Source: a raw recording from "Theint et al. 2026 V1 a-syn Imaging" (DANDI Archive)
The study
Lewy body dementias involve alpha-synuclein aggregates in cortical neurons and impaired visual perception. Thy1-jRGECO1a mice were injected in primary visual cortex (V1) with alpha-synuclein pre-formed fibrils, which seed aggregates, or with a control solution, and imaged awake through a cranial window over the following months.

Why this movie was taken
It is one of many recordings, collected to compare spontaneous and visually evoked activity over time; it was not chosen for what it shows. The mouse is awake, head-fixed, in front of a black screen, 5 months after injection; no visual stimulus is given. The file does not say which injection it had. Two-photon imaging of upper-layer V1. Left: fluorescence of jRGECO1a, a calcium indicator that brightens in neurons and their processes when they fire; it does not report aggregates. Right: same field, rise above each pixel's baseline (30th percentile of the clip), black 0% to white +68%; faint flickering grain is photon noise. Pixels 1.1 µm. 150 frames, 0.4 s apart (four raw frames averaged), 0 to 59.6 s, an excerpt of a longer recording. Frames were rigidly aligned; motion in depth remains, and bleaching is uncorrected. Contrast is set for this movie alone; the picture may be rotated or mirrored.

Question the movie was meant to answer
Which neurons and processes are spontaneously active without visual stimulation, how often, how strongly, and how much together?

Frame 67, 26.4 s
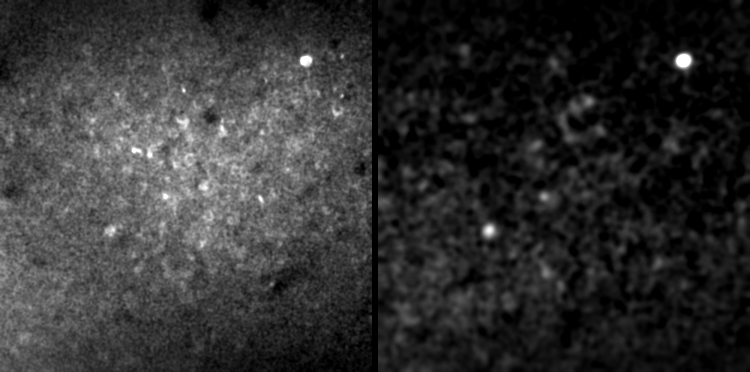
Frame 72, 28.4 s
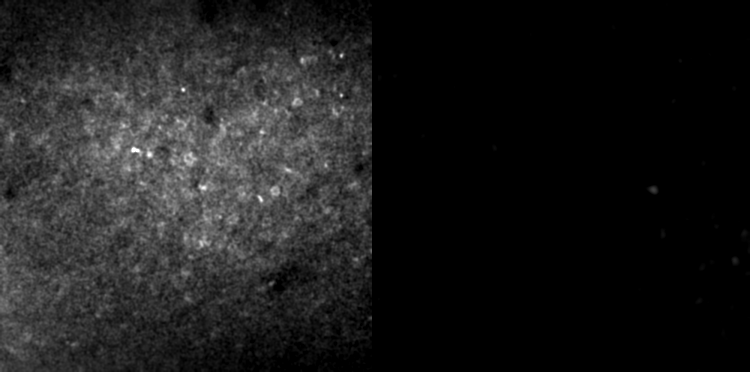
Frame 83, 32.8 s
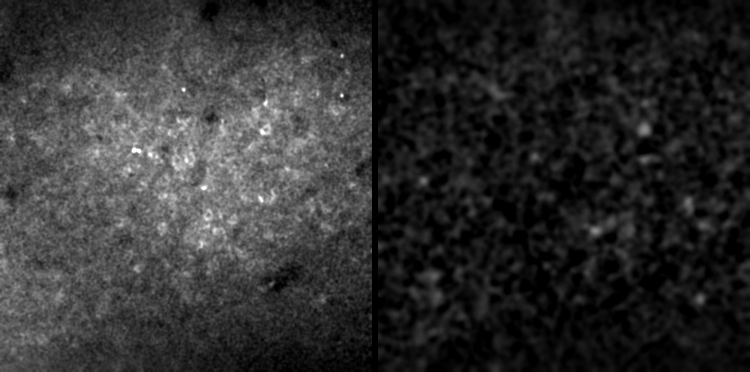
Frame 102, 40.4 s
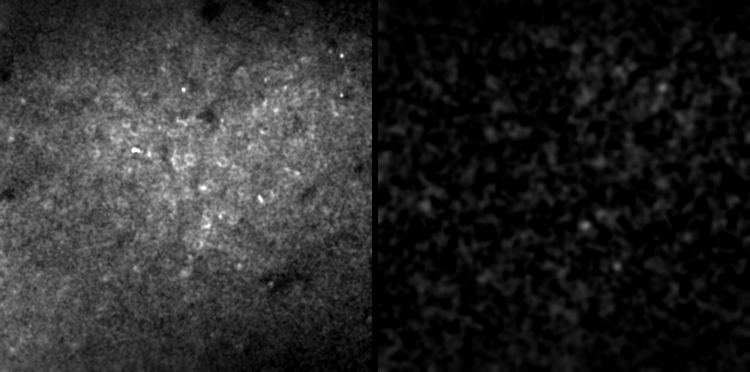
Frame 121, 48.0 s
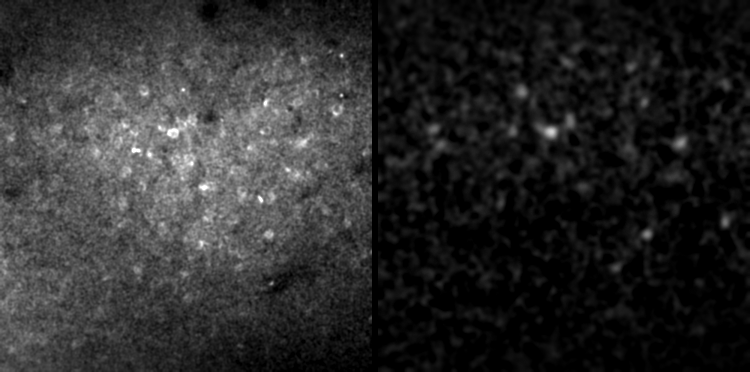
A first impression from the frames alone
The same cell body rises above baseline in three separate field-wide dips. Seen: at 28.4, 32.0 and 52.4 s almost the whole field is at or below baseline. In all three frames the clearest remaining rise is at the same place, and a cell-body ring stands out there in the raw image. The notes mention the ring at 28.4 and 32.0 s but not the third return. Inference: either the tissue moves to the same alternate depth in each dip, as a repeated behaviour could cause, or this neuron fires or stays bright when the population is quiet. The first reading would make the dips partly mechanical. The second would mark a neuron with inverse coupling to the population.

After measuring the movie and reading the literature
One cell brightens when its surroundings dim
In one minute of recording from one awake mouse, a single cell body stood out in all seven brief drops of the surrounding calcium signal and in none of the 125 frames away from them, but a small shift in imaging depth is not excluded.

What cannot be settled comes first. There is no z-stack, behaviour or electrical recording, and one test went against the neuronal reading: a field-wide pattern specific to the dips, computed without this cell, tracks the cell closely (r=0.76), leaving no separate relation with the field level. A small repeated depth shift could produce such a pattern.

The observation itself is solid. In this minute the background signal drops in seven episodes, and one soma rises above 4 SD in 7 of 7; it does so in 10 of 13 dip frames, 3 of 12 adjacent frames and 0 of 125 others. Detrending gives 7 of 8, and stricter cuts 6 of 7 and 3 of 5. The first reader saw three of these. Position repeats within about two pixels. Bright non-dip events nearby belong to a second, partly overlapping cell.

The gain is absolute in the strongest dips, 18-26%, but small at the clip start and at frame 36. Of 221 other sites, 210 brighten in none of seven episodes and only one in more than two. That is hard to explain by a new plane, which should bring in other cells. The soma also rises in frames 35 and 44 before the field pattern appears, and is silent in frame 82 although the pattern is present. Against this stand the adverse correlation above, a residual pattern that simple neuropil scaling does not explain, a pooled-mean test below its null, and puncta that proved insensitive as a depth gauge. I put neuronal firing at about 60% and depth motion at about 30%.

Timing is suggestive only. The soma crosses threshold a frame before the field in 3 of 6 episodes, one of them doubtful, and together with it in 3 of 6.

Could processing have made this? Averaging four frames cannot turn a field drop into a soma rise, but it hides order within 0.4 s. Rigid alignment removes lateral movement that might have betrayed depth motion. The one-minute excerpt limits the count to seven episodes. The dF/F panel is not needed: the ring is in the fluorescence.

No equally consistent cell appeared in five other movies; one partial candidate did, in mouse 698. The preprint could not be opened. The nearest paper opened, PMC5444901, shows interneurons spiking partly in DOWN states and governing transitions. What remains new is one awake V1 cell in a Thy1 line seen almost only around dips. Its type, cause and any link to synuclein are untested. The full 10 Hz recording with a z-stack would decide.

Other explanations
1. A small repeated depth shift (about 30%). FOR: soma follows the masked field pattern (r=0.76 overall, 0.75 within dip frames), better than it follows the field; pattern repeats only in dips; 44 positive spots; soma and pattern are both weaker at frame 46, where the field is lowest. AGAINST: 44 gains with only 5 losses, nearly all relative rather than absolute; soma without pattern at frames 35 and 44, pattern without soma at 82; in non-dip frames the pattern follows the field (r=-0.69) but not the soma (0.13), as a neuropil effect would. Puncta are only weak evidence: they hardly changed even in the frames least like the median, and punctum (150,134) rises 1.5-3.8 SD in every dip.
2. Laser or detector drop. AGAINST: cannot raise one soma; bright puncta lose mostly 4-7% at peak while the field loses about 12%. Under 3%.
3. Display or dF/F artefact. AGAINST: visible in the fluorescence panel. Under 2%.
4. Chance alignment after selection. AGAINST: circular shifts give at most -0.23 against -0.63, and a whole-field search also returns this site first. About 3%.
5. Contamination by the neighbour. AGAINST: two-cell unmixing. About 2%.

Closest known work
NEAREST OPENED: PMC5444901 (passages), anaesthetised and awake mice: PV and SST interneurons prefer UP states, but a small significant fraction of spikes falls in DOWN states, and they control transitions. Same: firing around entry into silence. Differs: identified interneurons that mainly fire in UP states. What would be left as new: one cell seen almost only around dips, in awake V1 of a Thy1 line, if it is neuronal firing.
PMC11934222 (passages), rat frontal cortex: a minority of neuron pairs anticorrelate in nonREM, through UP-state firing. It cites Valero et al. 2021 for DOWN-state spiking; that paper was not found and its content (Id2/Nkx2.1 interneurons in sleep) is from memory, a lead only.
PMC13171287 (passages), macaque V1/V4 population coupling and ON/OFF states: no OFF-preferring cell in the passages read.
PMC5519560 (abstract only): neuropil signals coherent across V1.

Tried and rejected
Single-disc trace (mixed two cells; unmixed). Contrast correlation across the field (static puncta score highly because the background changes). Pooled mean over detrended dip frames: target is the top site but only Z=0.70, below the shifted null 95% of 1.58, and below baseline or flat in 3-4 of 8 troughs; the shifted null lacks the 12% field drop, and pooling dilutes short transients, but it went against the finding. Secondary sites (234,285) and (225,337): mean absolute change 0 and +1%, not claimed. A neuropil-only model of the repeating dip pattern: failed, r 0.17 to 0.148. Grading with dip depth: within dip frames soma-field r is only -0.33. Image sharpness: background-normalised, so it rises in most dips (1.6-7.8 SD); it does not separate depth from neuropil.

